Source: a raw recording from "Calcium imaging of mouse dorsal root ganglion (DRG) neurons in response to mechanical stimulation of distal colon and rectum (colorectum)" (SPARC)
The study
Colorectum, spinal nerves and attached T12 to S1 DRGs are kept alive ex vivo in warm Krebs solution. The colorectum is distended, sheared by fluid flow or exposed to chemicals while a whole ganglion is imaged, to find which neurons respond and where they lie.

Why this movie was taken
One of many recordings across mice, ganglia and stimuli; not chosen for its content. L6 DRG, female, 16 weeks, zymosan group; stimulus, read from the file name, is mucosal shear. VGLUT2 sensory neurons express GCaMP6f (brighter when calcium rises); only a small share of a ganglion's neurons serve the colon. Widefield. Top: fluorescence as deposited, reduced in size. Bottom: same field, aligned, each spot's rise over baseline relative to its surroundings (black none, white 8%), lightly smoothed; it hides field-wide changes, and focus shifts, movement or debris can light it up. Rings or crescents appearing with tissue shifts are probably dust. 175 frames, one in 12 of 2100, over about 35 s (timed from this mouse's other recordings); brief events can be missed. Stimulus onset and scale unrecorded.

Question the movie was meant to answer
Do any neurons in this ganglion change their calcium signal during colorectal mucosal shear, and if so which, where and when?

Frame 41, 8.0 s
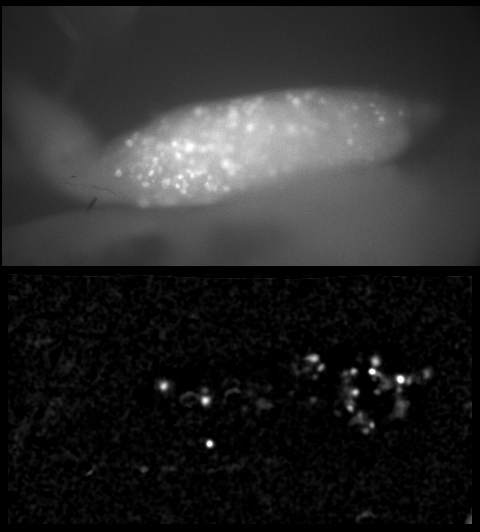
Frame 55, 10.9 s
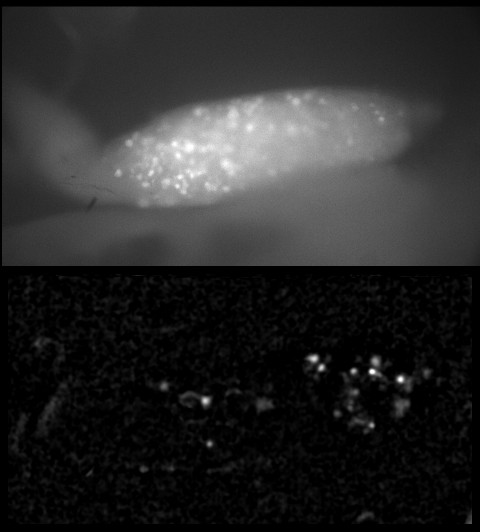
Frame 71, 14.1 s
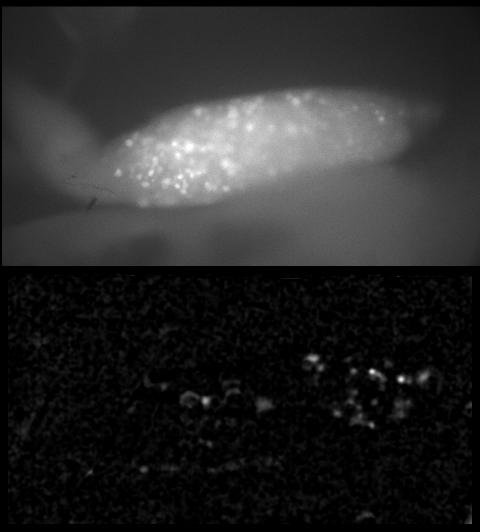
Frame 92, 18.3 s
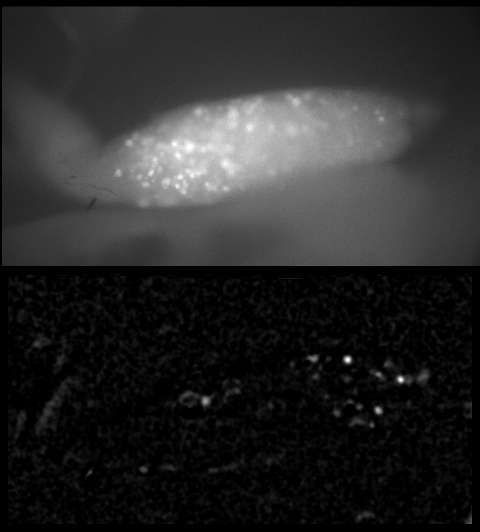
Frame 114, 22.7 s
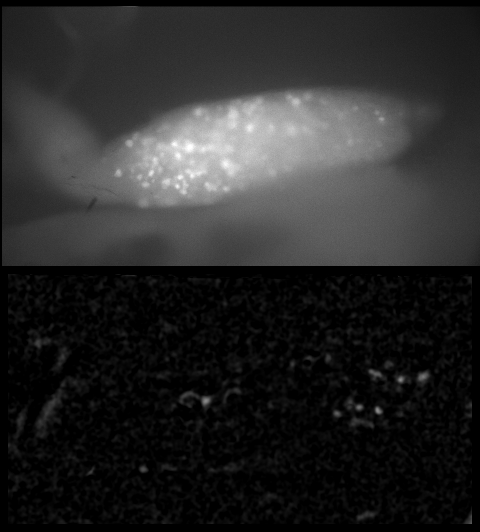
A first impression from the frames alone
Activity is handed over from early to late neurons at about 13 to 15 s without a new tissue jump. Seen: between 12.5 and 14.1 s the edge and upper-margin neurons and several far-end somata fall, and from about 14 to 15.3 s a late upper-margin neuron (to about 17%) and a deep far-end neuron (to about 11%) rise. The tissue stays nearly in place. Inference: a second phase of drive, such as a contraction, a moving fluid front or slow distension, may leave one set of receptive fields and reach another. Slow sensitization or a chemical released from the mucosa by shear could also recruit cells after a delay of about eight seconds. Independent adaptation plus two spontaneous starts remains possible.

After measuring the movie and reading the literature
One gut-sensing neuron joins eight seconds late
While fluid ran through a mouse's colon, nearly all of 26 active nerve cells changed when the flow appeared to start; around 14 seconds 4 of them rose and about 10 fell, but only one of the rising cells had been essentially silent, so a hand-over from one group to another is not shown.

Two tests the hand-over claim needs cannot be run: repeated flow in the same focal plane, and a record of flow, pressure or bowel movement. The counts available speak against a hand-over between groups. Only 1 of 26 measured neurons is essentially new at 14 s, and even it blips by about 2% when the tissue jumps at 6.5 s.

What is seen: most responders change by 8 s and then fade at their own pace, with half-falls from 7.4 to 29.3 s. Tissue stays displaced from 6.5 to 28.3 s, so flow probably lasted about 22 s; this is inferred. An upper-margin neuron rises at 14.0 s, peaks at 15% and is silent by 23 s. A deep far-end neuron, active since 7.2 s, steps from about 3% to 7% in the same second. Altogether 4 of 26 cells rise and 10 of 26 fall around then; the counts change to 4-5 and 8-14 with spot size.

Is the timing shared? The evidence is mixed. Falls alone and rises alone are not clustered. Total change was borderline with the first surround (p=0.055-0.093) and passes with neighbouring active cells masked (p=0.016-0.034 at three spot sizes). Random half-sized subsets mostly do not reach significance. Independent adaptation plus coincident individual changes stays slightly ahead of a shared second phase.

The same ganglion's other shear run shows that a second phase can occur: 7 of 12 responders rise at 19.7-21.7 s, as the ganglion shifts by about a pixel, while 0 of 93 controls do. It does not repeat the 14 s event, and the late neuron is not seen there (best rise 0.9%). The lab's 2021 bath recipe lists no nifedipine, unlike its 2019 study, so contraction is possible. Cause and mechanism are untested.

Could processing have made it? The display panel subtracts surroundings and smooths, so it can turn a field-wide change into local ones; the traces come from the aligned upper panel instead. Surround subtraction does affect the statistics, as the masked and unmasked results differ. The late neuron is a compact spot and controls are flat. Keeping one frame in 12 cannot create a rise lasting seconds, but can hide brief earlier firing, so 'silent' means no sustained signal. The movie is widefield and single-plane, so cells out of focus are missed.

The nearest opened paper (PMC6513768) classes shear-responsive neurons without delayed recruitment in the passages read; a review covers varied adaptation and contraction-driven firing. New here: one late starter and a borderline clustering, in one run.

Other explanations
1. Shared mechanical second phase (contraction, fluid front, flow change), about 40%. For: masked-surround clustering p=0.016-0.034. In Lyr2, 7 of 12 responders rise at 19.7-21.7 s against 0 of 93 controls, as the ganglion shifts about 1 px; rise clustering p<=0.001, so such a phase can occur in this preparation. The 2021 Krebs recipe lists no nifedipine, the 2019 one does, so contraction may not have been blocked. Against: no comparable tissue shift at 14 s here; no pressure or bowel record; Lyr2's total change at that time is not significant (p=0.10-0.22).

2. Delayed chemical release or sensitization, about 5%. For: a delay of about 8 s would fit; zymosan group. Against: Lyr2's later wave comes about 15 s after onset and with movement. No direct test possible.

3. Artefact of focus, motion, dust or processing, about 3% for the late neuron. Against: soma-sized spot, flat controls. The arcs at x180-240 that appear at 6.5 s are the artefact class. The small blip at 6.5 s in the late neuron could be motion.

4. Start unrelated to flow: not separable from the best explanation; x209,y177 shows that ongoing firing exists.

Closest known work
Nearest: PMC6513768 (opened by keyword). Same lab, indicator and shear stimulus, 791 afferents classed and mapped; nifedipine and indomethacin in the bath; the passages read give no delayed recruitment. What is left as new is one late starter and a borderline clustering of changes at 14 s, in one run.
PMC7991386 (opened): source; same preparation and stimulus; no latency analysis in the text read.
PMC6288476 (review, opened by keyword): mucosal afferents silent at rest, brief burst to light stroking; muscular afferents respond to contraction; pelvic muscular afferents adapt more slowly than splanchnic ones. Covers varied adaptation and contraction-driven firing, not a second wave in DRG somata under flow.
PMC3791392 (opened by keyword): calcium imaging of stretch-evoked firing at rectal afferent endings under nifedipine; different site and stimulus.
Searches gave no nearer match; they cover titles and abstracts only.

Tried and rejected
- The late neuron's 2-3.5% blips at distension step edges as phasic responses: no soma in the difference images, sharp motion there.
- Lyr2 as the simultaneous second focal plane of the same trial (the microscope records two): onset about 1 s earlier, different motion and different traces in shared cells, so used as a separate run.
- Whole-window shuffle: too lenient. First jitter null (p=0.67) let onset steps leak in. Replaced by reflected local jitter, repeated with masked surround and three spot sizes.
- The hand-picked 13-cell subset as evidence: random subsets do not reproduce it reliably.
- The frame-73 blip as a trigger: one frame, about 0.2 px, consistent with alignment rounding.
- Motion as the cause of Lyr2's 20.7 s rises: 0 of 93 controls rise by more than 1%.
- T13 and L2 shear movies: one clear responder each (peaks near 25 s and 22 s); stimulus onset unknown, so latency cannot be tested.

